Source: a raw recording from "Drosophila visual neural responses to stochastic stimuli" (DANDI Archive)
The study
The authors image neurons of the motion-detection circuit in the optic lobe of living fruit flies during visual stimulation. They alter ion channel expression in single cell types to ask how the timing of inputs to the direction-selective T4 (light edges) and T5 (dark edges) cells relates to the speed tuning of motion detection.

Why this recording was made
It is one of many, with several flies per genotype. By its label (T4T5_GC6f_Mi1_IsolatedBars) this female is a genetic control: Mi1 driver, no manipulation, for comparison with flies overexpressing the potassium channel slowpoke in Mi1, an excitatory input to T4. T4 and T5 express GCaMP6f (brighter when calcium rises; 930 nm excitation). Left: fluorescence. Right: dF/F against each pixel's 25th percentile in the clip, black -37.9%, white +453.9%. The clip covers 0-59.69 s of a longer session (raw frames 1-780 of 12762), four raw frames averaged per movie frame, about 0.31 s each, assuming 13 Hz (the series header says 3 Hz, taken to be an error). Brief events are blurred. The session included isolated bars, but what was shown during this clip, and when, is not stored. Stripes or uniform flicker are probably stray stimulus light. Motion correction can leave black margins and jumps. Scale and orientation are not recorded; no structure is labelled. The clip was not chosen for its content and may be uneventful.

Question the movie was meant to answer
Do calcium signals in T4 and T5 change during the session in this control fly and, if so, where and when?

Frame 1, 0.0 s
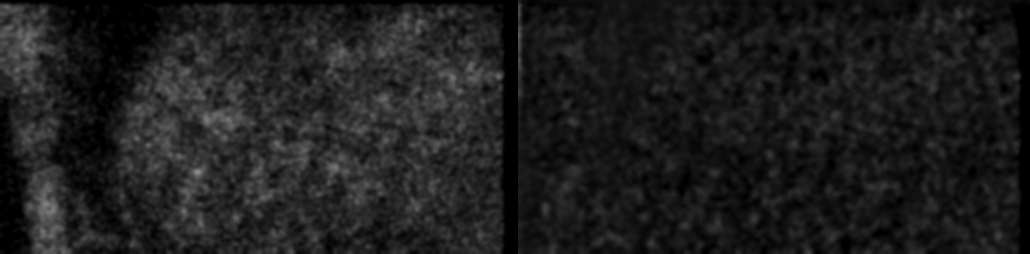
T4 and T5 neurons are the first direction-selective cells in the fly's motion pathway. From other work, T4 dendrites in the medulla combine differently timed inputs about light edges, including excitation from Mi1, and T5 dendrites do the same for dark edges in the lobula. Both send axons into the lobula plate, where four layers of terminals each prefer one direction of motion. Because the computation depends on input timing, adding the slowpoke potassium channel to Mi1 should test whether reshaping that input shifts T4's speed tuning. This control carries the Mi1 driver without that change, so it should show how the unmodified circuit responds.

At this moment the T4 and T5 processes appear to be near rest. GCaMP6f glows dimly and diffusely through a broad expanse of neuropil, probably lobula plate terminals, and dF/F there is low and grainy, with no patch of terminals standing out. A dark gap with little indicator separates this expanse from a narrower labelled strip, which could be another neuropil or a tract of T4/T5 fibres. T4 and T5 share the same indicator, so fluorescence alone cannot tell them apart. The mottling is mostly photon noise, and weak activity could hide beneath it.

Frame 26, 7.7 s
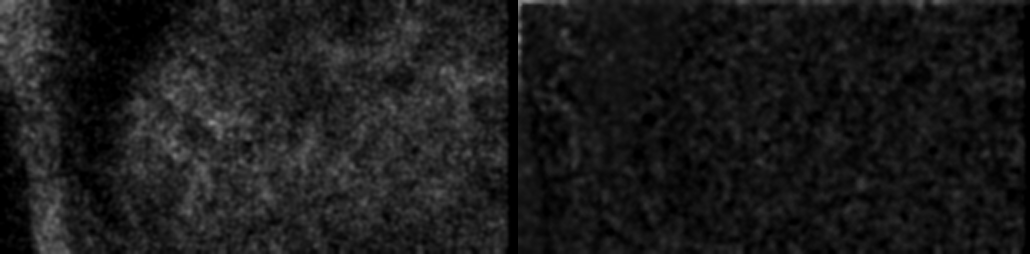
The T4 and T5 processes stay quiet for these nearly eight seconds: dF/F remains low and grainy across the neuropil, and no patch of terminals brightens and then decays. The simplest reading is that few of these cells were being strongly driven. In other work, T4 and T5 respond weakly to static or uniform scenes and release little calcium signal until an edge moves through their receptive fields, so a blank or still display would probably look like this. Weak or very brief responses could still be lost in the noise.

The earlier note put the mottling down mostly to photon noise, but some coarser bright patches near the neuropil's rounded margin persist in place, so they probably reflect denser terminals or more indicator. By 7.7 s faint dF/F outlines the narrow labelled strip, which has shifted slightly, so tissue movement explains this better than calcium entry.

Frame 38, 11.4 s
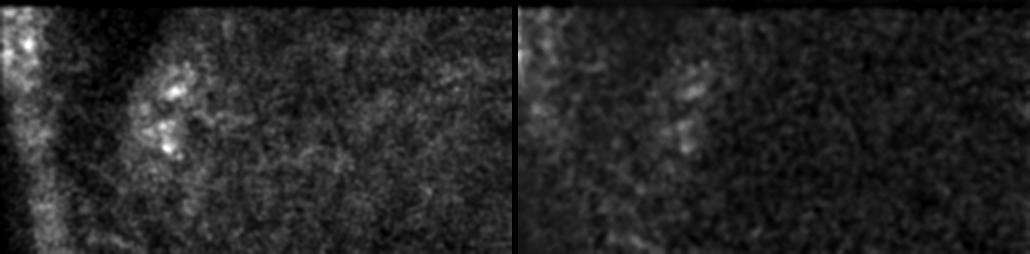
The T4 and T5 processes leave rest with a weak, brief response, and then a stronger one begins. A faint patch rises in the far part of the neuropil at 8.6 s, and at 8.9 s the near end of the narrow strip brightens by about 70%. At 9.2 s the response peaks: the strip, an oblique band of processes near the rounded margin and a small patch deeper inside are active together. The band fades from 9.5 s, while the deep patch shifts further inward until 10.5 s and is dim by 10.8 s. At 11.4 s two compact clusters near the margin begin to light up together with the far end of the strip. The tissue moves far too little to explain such concentrated gains.

A faint glow of similar size in labelled tissue and in the unlabelled gap appears from about 9.2 s. It is probably stray stimulus light, which would mean the display has brightened.

Activity within the strip appears at successive positions. Because T4 and T5 arrays are retinotopic, an edge or bar crossing the visual field could recruit neighbouring columns in turn. That is a guess, as the stimulus is unknown. The strip's rise makes it likely to contain active T4/T5 processes, though whether dendrites or axons remains unclear.

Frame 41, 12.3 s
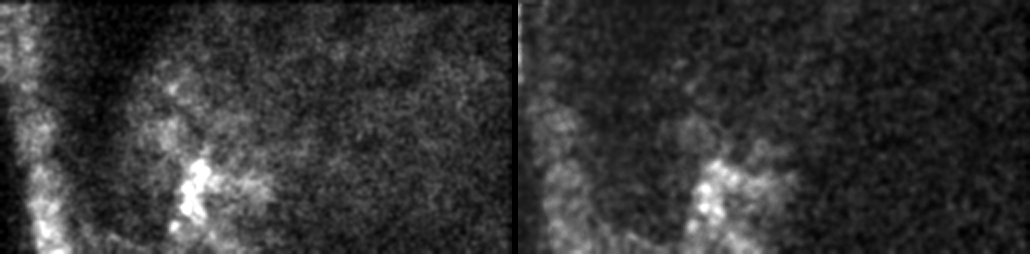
T4/T5 activity now travels across the array as a wave. The two clusters near the neuropil margin, only beginning to rise at 11.4 s, peak at 11.7 s and fade as a neighbouring oblique column surges to the top of the dF/F scale at 12.0 s. By 12.3 s that column is falling, while a weaker patch extends deeper into the neuropil. Over the same second, the strip's peak moves from the end lit at 11.4 s towards its opposite end.

These matched sweeps support the retinotopic reading: a moving edge or bar probably drives successive columns in both regions. Each site rises and falls within a few hundred milliseconds, too locally for tissue movement. The deeper patch's later rise could reflect another terminal layer or simply other columns. A thin fibre between strip and neuropil brightens from 11.7 to 12.0 s, then dims, consistent with a T4 or T5 axon carrying calcium signal, which would make the strip a dendritic layer. Most of the broad neuropil stays quiet.

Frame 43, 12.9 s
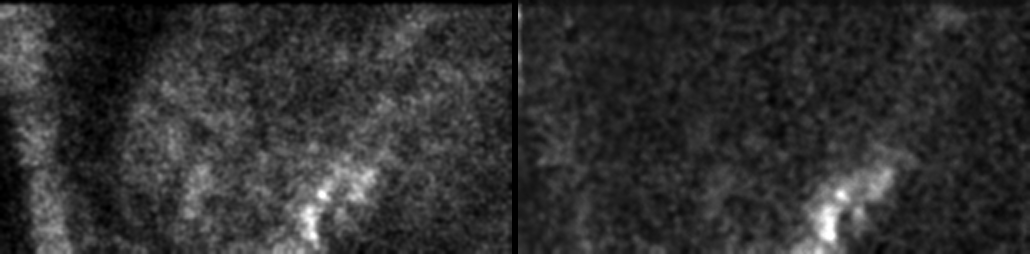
T4/T5 activity passes from the terminals near the neuropil margin to processes deeper inside. By 12.6 s the marginal column has collapsed to a few bright puncta, probably boutons where calcium lingers longest, while weaker active tissue along the edge of the view connects it to an oblique band that is beginning to brighten. By 12.9 s that band fires strongly, and the first column and the connecting patch are nearly back to rest.

The connecting activity makes this look like one wave recruiting further columns, although the band's elongated shape would also fit a second terminal layer with a different preferred direction. T5 dendrites in the lobula are an alternative, since nothing here marks the neuropil boundary. The narrow strip fades and does not rise with the deep band. Its own wave had already run from its far end to its near end by 12.0 to 12.3 s, so if the strip holds the matching dendrites, those serving the deep band may lie beyond its visible end.

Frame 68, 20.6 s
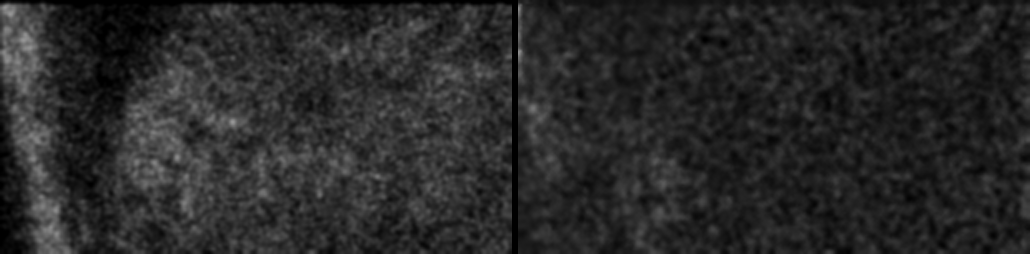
The deep band of T4/T5 processes carries the wave onward and then shuts off. It peaks at 13.2 s, its active part moves along the same oblique line towards the far side at 13.5 and 13.8 s, and only a faint rise remains there at 14.2 s. That advance supports a stimulus crossing the visual field and recruiting neighbouring columns. By 15.4 s the deep neuropil shows no local activity.

A weaker but sustained calcium rise then builds near the rounded margin and along the strip. In both it grows from about 15 s, peaks near 17.5 to 18 s at roughly half above resting fluorescence, and declines gradually, so that about a fifth is left at the margin by 20.6 s. GCaMP6f usually decays within about a second and the tissue barely moves, so this reflects continuing calcium entry. Tonic drive by a bright display is one explanation, spontaneous input another.

The faint uniform glow seen since about 9.2 s persists throughout and is equally strong in the unlabelled gap, so that part of the raised dF/F is probably stray stimulus light.

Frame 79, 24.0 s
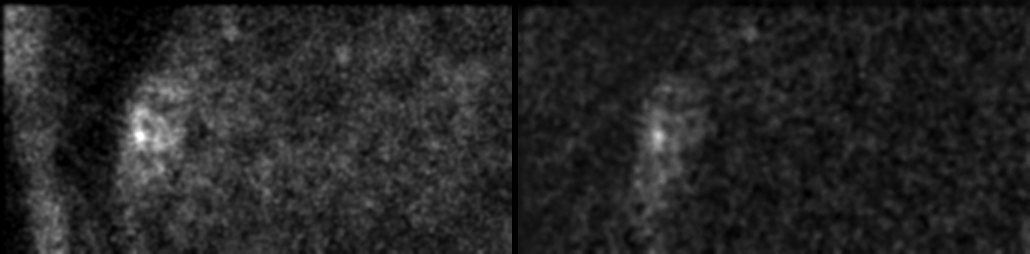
The sustained activity of the T4/T5 terminals near the rounded margin ebbs away, then a local group fires abruptly. The margin's calcium, still about a fifth above rest at 20.6 s, declines gradually to near baseline by 23.1 to 23.4 s, and the strip falls with it. At 23.7 s a thin line of processes along the neuropil's outermost edge brightens faintly. By 24.0 s calcium has risen sharply in a compact cluster there, brightest in one punctum that is probably a bouton or a few packed together, with a weaker rise along the margin. The local gain is too large for movement.

This margin was also active around 12 s, so an edge has probably re-entered the visual field these columns serve. This time the strip shows no rise, which weakens the earlier idea that it holds these terminals' dendrites. It may serve other columns or cells driven by a different kind of edge. The deeper layer also stays quiet, so the drive is confined to one subset of cells so far.

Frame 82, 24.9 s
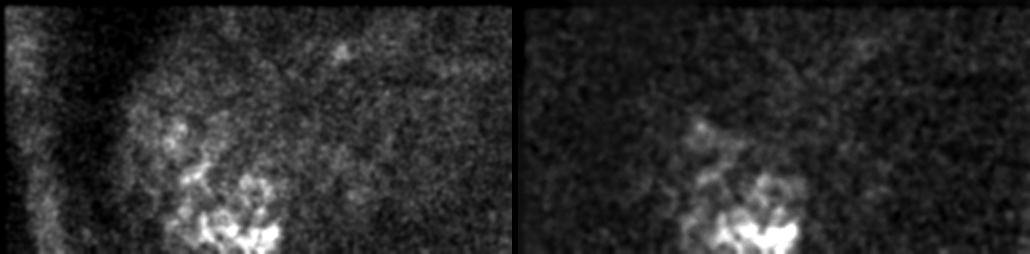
The calcium rise at the margin at 24.0 s was the leading edge of a wave, which now sweeps inward through T4/T5 terminals. By 24.3 s that first bouton has dimmed and a chain of puncta just inside it fires, one saturating dF/F. At 24.6 s these fade as activity broadens deeper, and by 24.9 s a dense cluster beyond them surges, cut off by the edge of the view, while the earlier sites are nearly at rest. The strip and neuropil margin hold almost still, so this is not tissue movement.

A moving edge or bar probably recruits neighbouring columns in turn, each active for only a few hundred milliseconds. A fainter streak elsewhere in the neuropil also shifts inward from 24.3 to 24.6 s, perhaps another layer driven weakly by the same stimulus. So the drive was not confined to one small subset, as I suggested at 24.0 s. The strip still shows no clear rise, so these cells' dendrites probably lie elsewhere.

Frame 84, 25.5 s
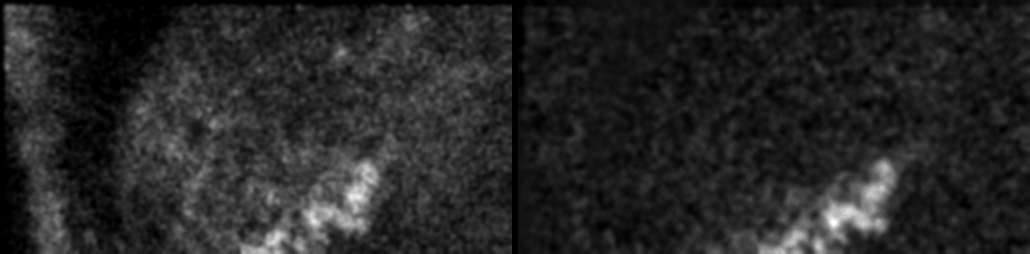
The wave of T4/T5 activity leaves the terminals it swept through and moves into an oblique band deeper in the neuropil. At 25.2 s the dense cluster at the edge of the view narrows but still saturates dF/F, while a dim rise spreads into tissue ahead of it. By 25.5 s the cluster has faded and the band fires along its length, less intensely than the cluster did. The marginal terminals are back at noise level and the strip stays quiet.

This repeats the earlier path, margin at 11.4 s and deep band at 12.9 s, then margin at 24.0 s and band now, with the same roughly 1.5 s delay. That favours an edge crossing the same columns in the same direction over spontaneous firing. The luminance change seems to differ, however. The faint uniform glow that appeared with the first responses dims during this sweep and has gone from the unlabelled gap by 25.5 s. If it is stray stimulus light, the first strong wave followed a light edge and this one follows a dark edge. In other work T4 responds to moving light edges and T5 to dark ones [PMC5582866], so T5 may dominate here. A strip made of T4 dendrites would then stay silent, as it does.

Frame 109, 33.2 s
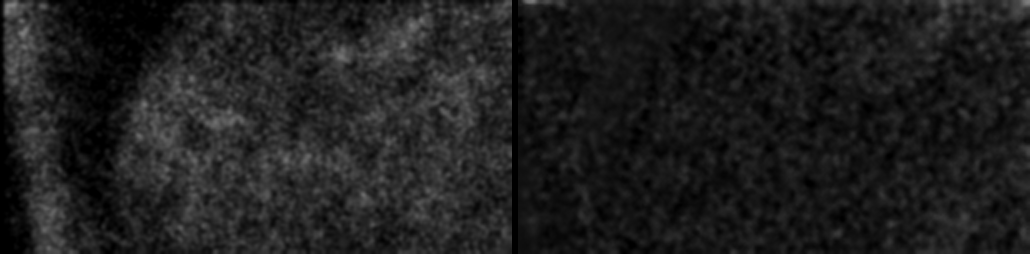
The T4/T5 wave runs on to the neuropil's far side, and then the processes rest for about six seconds. The band that was firing at 25.5 s weakens at 25.8 s as activity moves along the same oblique line. By 26.2 s processes near the far side fire moderately, by 26.5 s they are fading, and by 26.8 s only a trace is left. A similar onward shift ended the first strong burst at 13.8 to 14.2 s, so both waves crossed the neuropil from the margin towards the far side. The fast shutoff fits GCaMP6f clearing once calcium entry stops.

From 27.1 to 32.9 s neither the neuropil nor the strip shows a local rise, and the uniform glow is absent, so the display is probably dark and still. Unlike after the first burst, the margin shows no sustained activity, so that was not a fixed aftermath of a sweep; it may have depended on a bright display. A slight rise near the neuropil's far side at 33.2 s is too weak to interpret alone.

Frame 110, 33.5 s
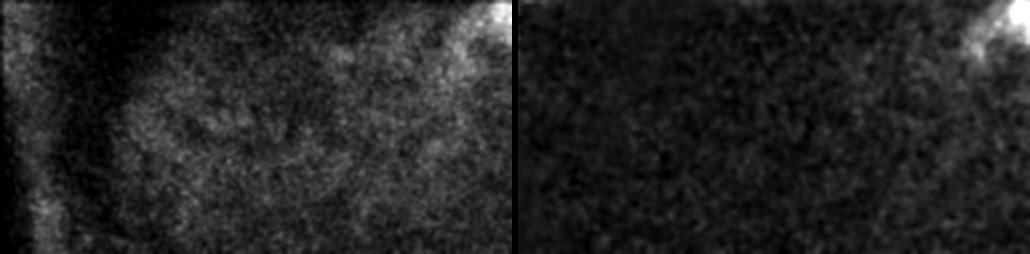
A group of T4/T5 processes on the neuropil's far side, away from the strip, fires abruptly and ends the quiet period. Within about 0.3 s, calcium there rises from near baseline until dF/F saturates at the edge of the view, and a weaker oblique tail with one brighter patch, perhaps a few boutons, reaches into the neuropil. Raw fluorescence rises at the same place while the rest of the tissue holds nearly still, so calcium entry explains this better than movement. The faint rise at 33.2 s was therefore probably its onset.

The rounded margin and strip stay at noise level, whereas the strong bursts at 11.4 and 24.0 s began at the margin. An edge may now be entering through a different part of the visual field, moving in another direction, or driving a differently tuned layer. One frame cannot separate these, and the most active cells may lie outside the view. If this is a sweep, neighbouring columns should fire next.

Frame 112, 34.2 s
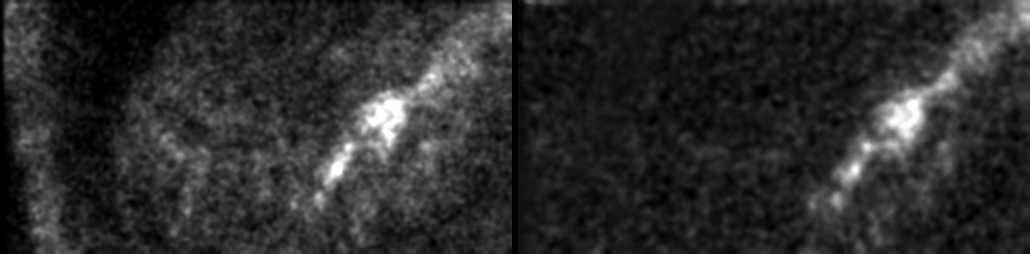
The new burst is a wave that runs through T4/T5 processes along one narrow band, as expected if a sweep had begun at 33.5 s. By 33.8 s calcium has risen along an oblique track reaching from the far side into the neuropil. By 34.2 s a dense cluster midway along it saturates dF/F and a chain of puncta, probably boutons, fires ahead of it. The processes that fired first have dimmed but remain above baseline, probably because GCaMP6f has not fully cleared.

A moving edge recruiting neighbouring columns within a single terminal layer would produce this lengthwise advance in a thin band. A weaker arc beside the band appears at 33.8 s and has mostly faded by 34.2 s, perhaps an adjacent layer for which this motion is less preferred; T5 dendrites remain possible. The rounded margin and strip show no clear dF/F rise, so this burst, unlike the earlier two, does not begin with the marginal terminals, suggesting a different stimulus direction or position.

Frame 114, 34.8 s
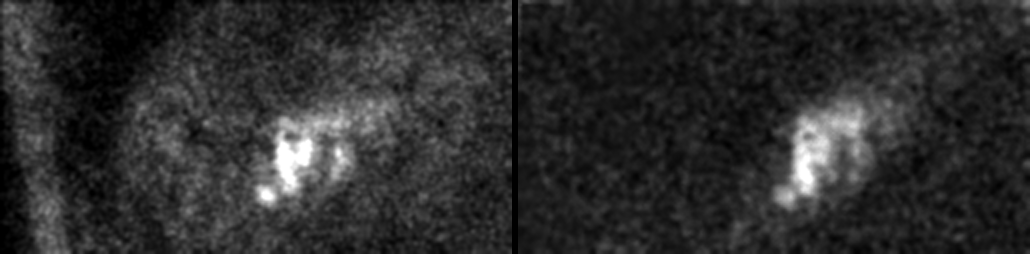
The wave keeps travelling through the T4/T5 processes, away from the far side and towards the rounded margin, handing activity to the next group. By 34.5 s the cluster that saturated dF/F at 34.2 s has dimmed, and moderate activity spreads over the processes just ahead. By 34.8 s a dense cluster there surges, with a bright punctum, probably one bouton or a few, at its leading side. The starting end of the band is nearly back to rest. Small image shifts cannot explain this relay.

This sweep runs roughly opposite to the earlier two, which went inward from the margin, so the edge has probably reversed direction and may be driving a differently tuned layer. The active tissue is no longer a thin band: a weaker parallel branch lies beside the main cluster, joined to it by a bridge. That weakens my single-layer reading at 34.2 s; branching terminals or two adjacent layers would also fit. The margin and strip remain quiet.

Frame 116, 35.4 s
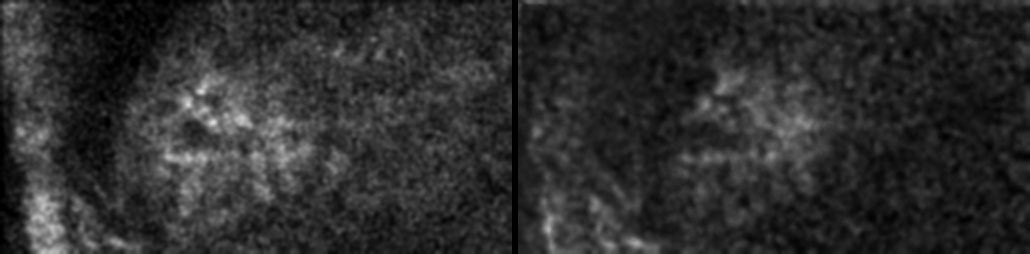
The wave of T4/T5 activity weakens and breaks up as it nears the rounded margin. By 35.1 s the dense cluster has split into separate puncta, probably boutons of different cells, while a faint rise spreads ahead of them. By 35.4 s only a low haze remains there, and weaker dF/F reaches a few puncta and a thin line of processes close to the margin. The edge has probably nearly finished crossing these cells' visual field, or drives the last columns poorly.

The strip's near end and thin fibres in the gap between strip and neuropil also brighten from 35.1 s, the near end by more than half at 35.4 s. Similar co-activity occurred around 9 and 12 s. The rise is large and the tissue barely shifts sideways, so calcium is the likelier cause, although a small focus change cannot be excluded. The fibres may be axons linking the two regions. The faint uniform glow also returns to the gap by 35.4 s, as it did with the first responses. If it is stray light, the strip fires when the display brightens, which would suit T4 dendrites responding to light edges.

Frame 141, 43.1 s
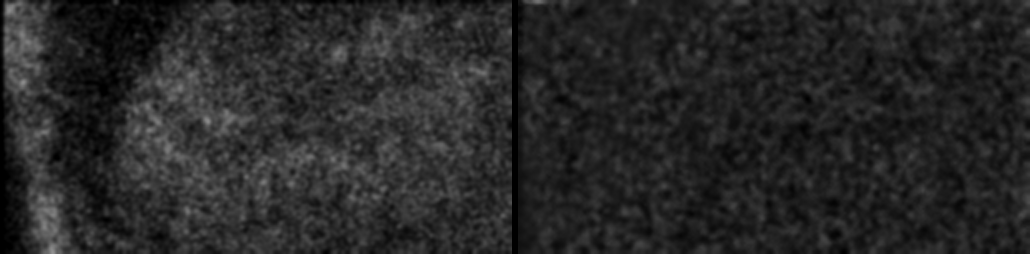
The T4/T5 processes complete their third strong burst and return to rest. In the strip, activity runs from the near end at 35.4 s to the far end at 36.0 s, the reverse of the strip's own wave around 12 s, just as the neuropil sweep was reversed. Such an ordered advance is hard to explain by a focus change and supports calcium in retinotopically arranged strip processes. The last neuropil activity is a faint arc along the rounded margin at 36.0 s. By 36.6 s the haze, puncta, margin, strip and gap fibres are close to baseline, so calcium entry stopped and GCaMP6f cleared within about 1.2 s.

From then to 43.1 s no local group fires. The faint uniform glow persists, of similar size in labelled tissue and in the unlabelled gap, so it is probably stray light from a bright display rather than calcium. Above it, the margin and strip hold at most a slight rise, far weaker than the sustained activity after the first strong burst. Between bursts, these control cells show little sustained or spontaneous activity here.

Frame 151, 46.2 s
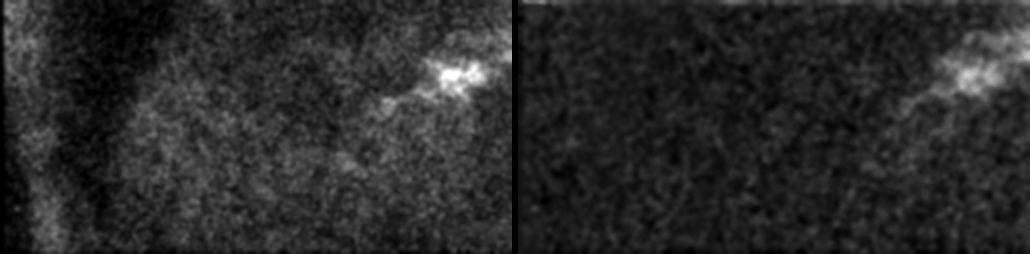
The T4/T5 processes stay at rest until 45.5 s, then a fourth strong burst begins on the neuropil's far side. At 45.8 s calcium rises in short segments of processes at the edge of the view. By 46.2 s it has risen strongly along an oblique track reaching inward, with a bright cluster partway along and a thin, beaded tail, perhaps a short chain of boutons. Raw fluorescence rises at the same place while the strip and margin hold nearly still and show no rise, so movement does not explain it.

The burst resembles the third one at 33.5 to 33.8 s, including a much fainter branch beside the main track. The same or neighbouring cells have probably been driven again, by an edge entering the same part of the visual field. The onsets are about 12.3 s apart, close to the 12.6 s between the two strong bursts that began at the margin, which favours a structured stimulus sequence over spontaneous firing. The two stimuli may differ in luminance, however: the faint uniform glow was absent when the third burst began and is present now. If the path is repeated, processes nearer the margin should fire next.

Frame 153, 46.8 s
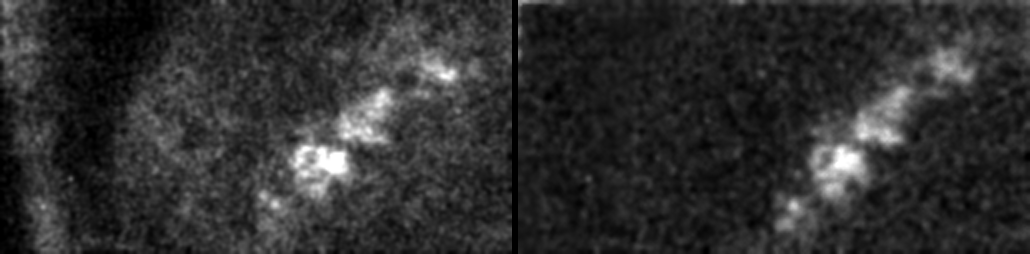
The fourth burst grows into a wave that runs along the T4/T5 processes from the far side, partway towards the rounded margin, much as the third one did and as expected if an edge again moved in the same direction. By 46.5 s a cluster near the starting end peaks while calcium has jumped from near baseline in several clusters further along. By 46.8 s that first cluster is fading, a leading one saturates dF/F, and a pair of puncta, probably boutons, lights up ahead of it.

Several clusters glow together, probably because GCaMP6f clears more slowly than the edge advances, though a wide stimulus could also do this. The clumps may be groups of boutons from neighbouring columns. The leading clump surrounds a dark core, perhaps an unlabelled neurite such as a tangential-cell branch, which T4/T5 terminals contact in the lobula plate.

The faint side branch does not strengthen, so activity stays in one band, consistent with a single layer. The strip and margin remain quiet.

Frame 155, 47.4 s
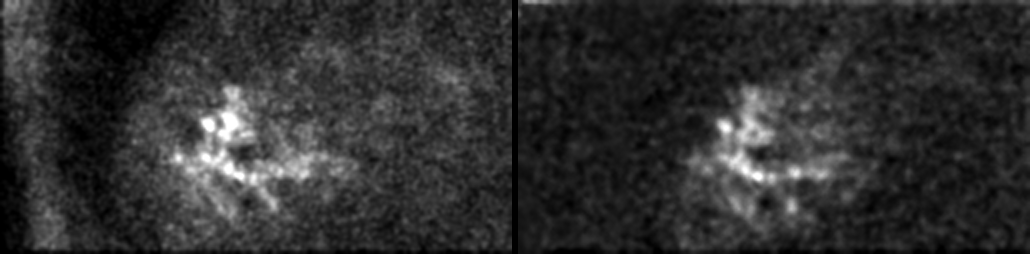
The wave reaches T4/T5 processes close to the rounded margin, so the fourth burst follows much the same route as the third, over a similar time. By 47.1 s the cluster that saturated dF/F has given way to processes just ahead, and the pair of puncta has strengthened. By 47.4 s those sites have faded and calcium is high in a compact clump nearer the margin and in a beaded line curving back into the neuropil. The far-side starting end is near baseline.

The beads are probably boutons strung along fine axon branches, and thin streaks fanning out beside them may be individual neurites. Dark holes remain among them, perhaps unlabelled neurites. The active tissue now splits into a clump and a line, which weakens my single-layer reading at 46.8 s: branching terminals or a second layer would also fit. The strip shows no rise, unlike at 35.4 s, although the direction is the same. The uniform glow is dimming during this sweep, whereas it appeared near the end of the third. A dark edge driving T5, with T4 dendrites in the strip left silent, would explain both, but this rests on reading the glow as stray light.

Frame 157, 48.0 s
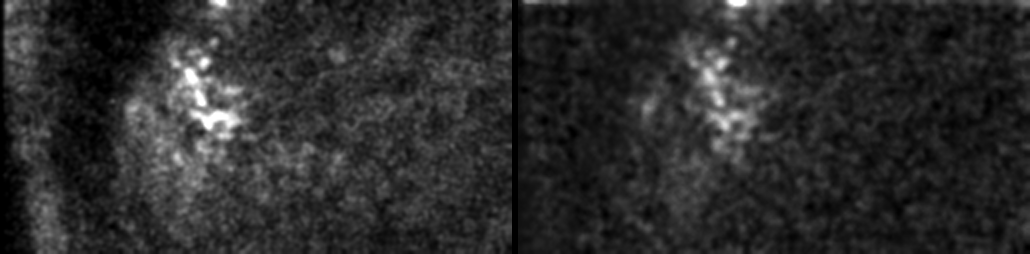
The fourth wave is still advancing: T4/T5 processes near the rounded margin surge and then break up. By 47.7 s the clump saturates dF/F and neighbouring processes on both sides join it, while the beaded line trailing back into the neuropil has mostly faded. That order suggests the edge passed the line's columns first and then recruited many cells in the clump almost together. By 48.0 s the clump has collapsed to scattered puncta, probably boutons, with a short chain of them leading towards the neuropil's edge. This breakup resembles the third sweep's at 35.1 s.

A compact spot at the edge of the view, near the gap, goes from a faint glow to saturation within about 0.3 s. It is bright in raw fluorescence too, so it is probably boutons or an axon bundle extending outside the view. Calcium also rises along the outermost margin at 48.0 s, by more than the accompanying slight image shift would explain, so the wave has reached the neuropil's edge. The strip shows no rise.

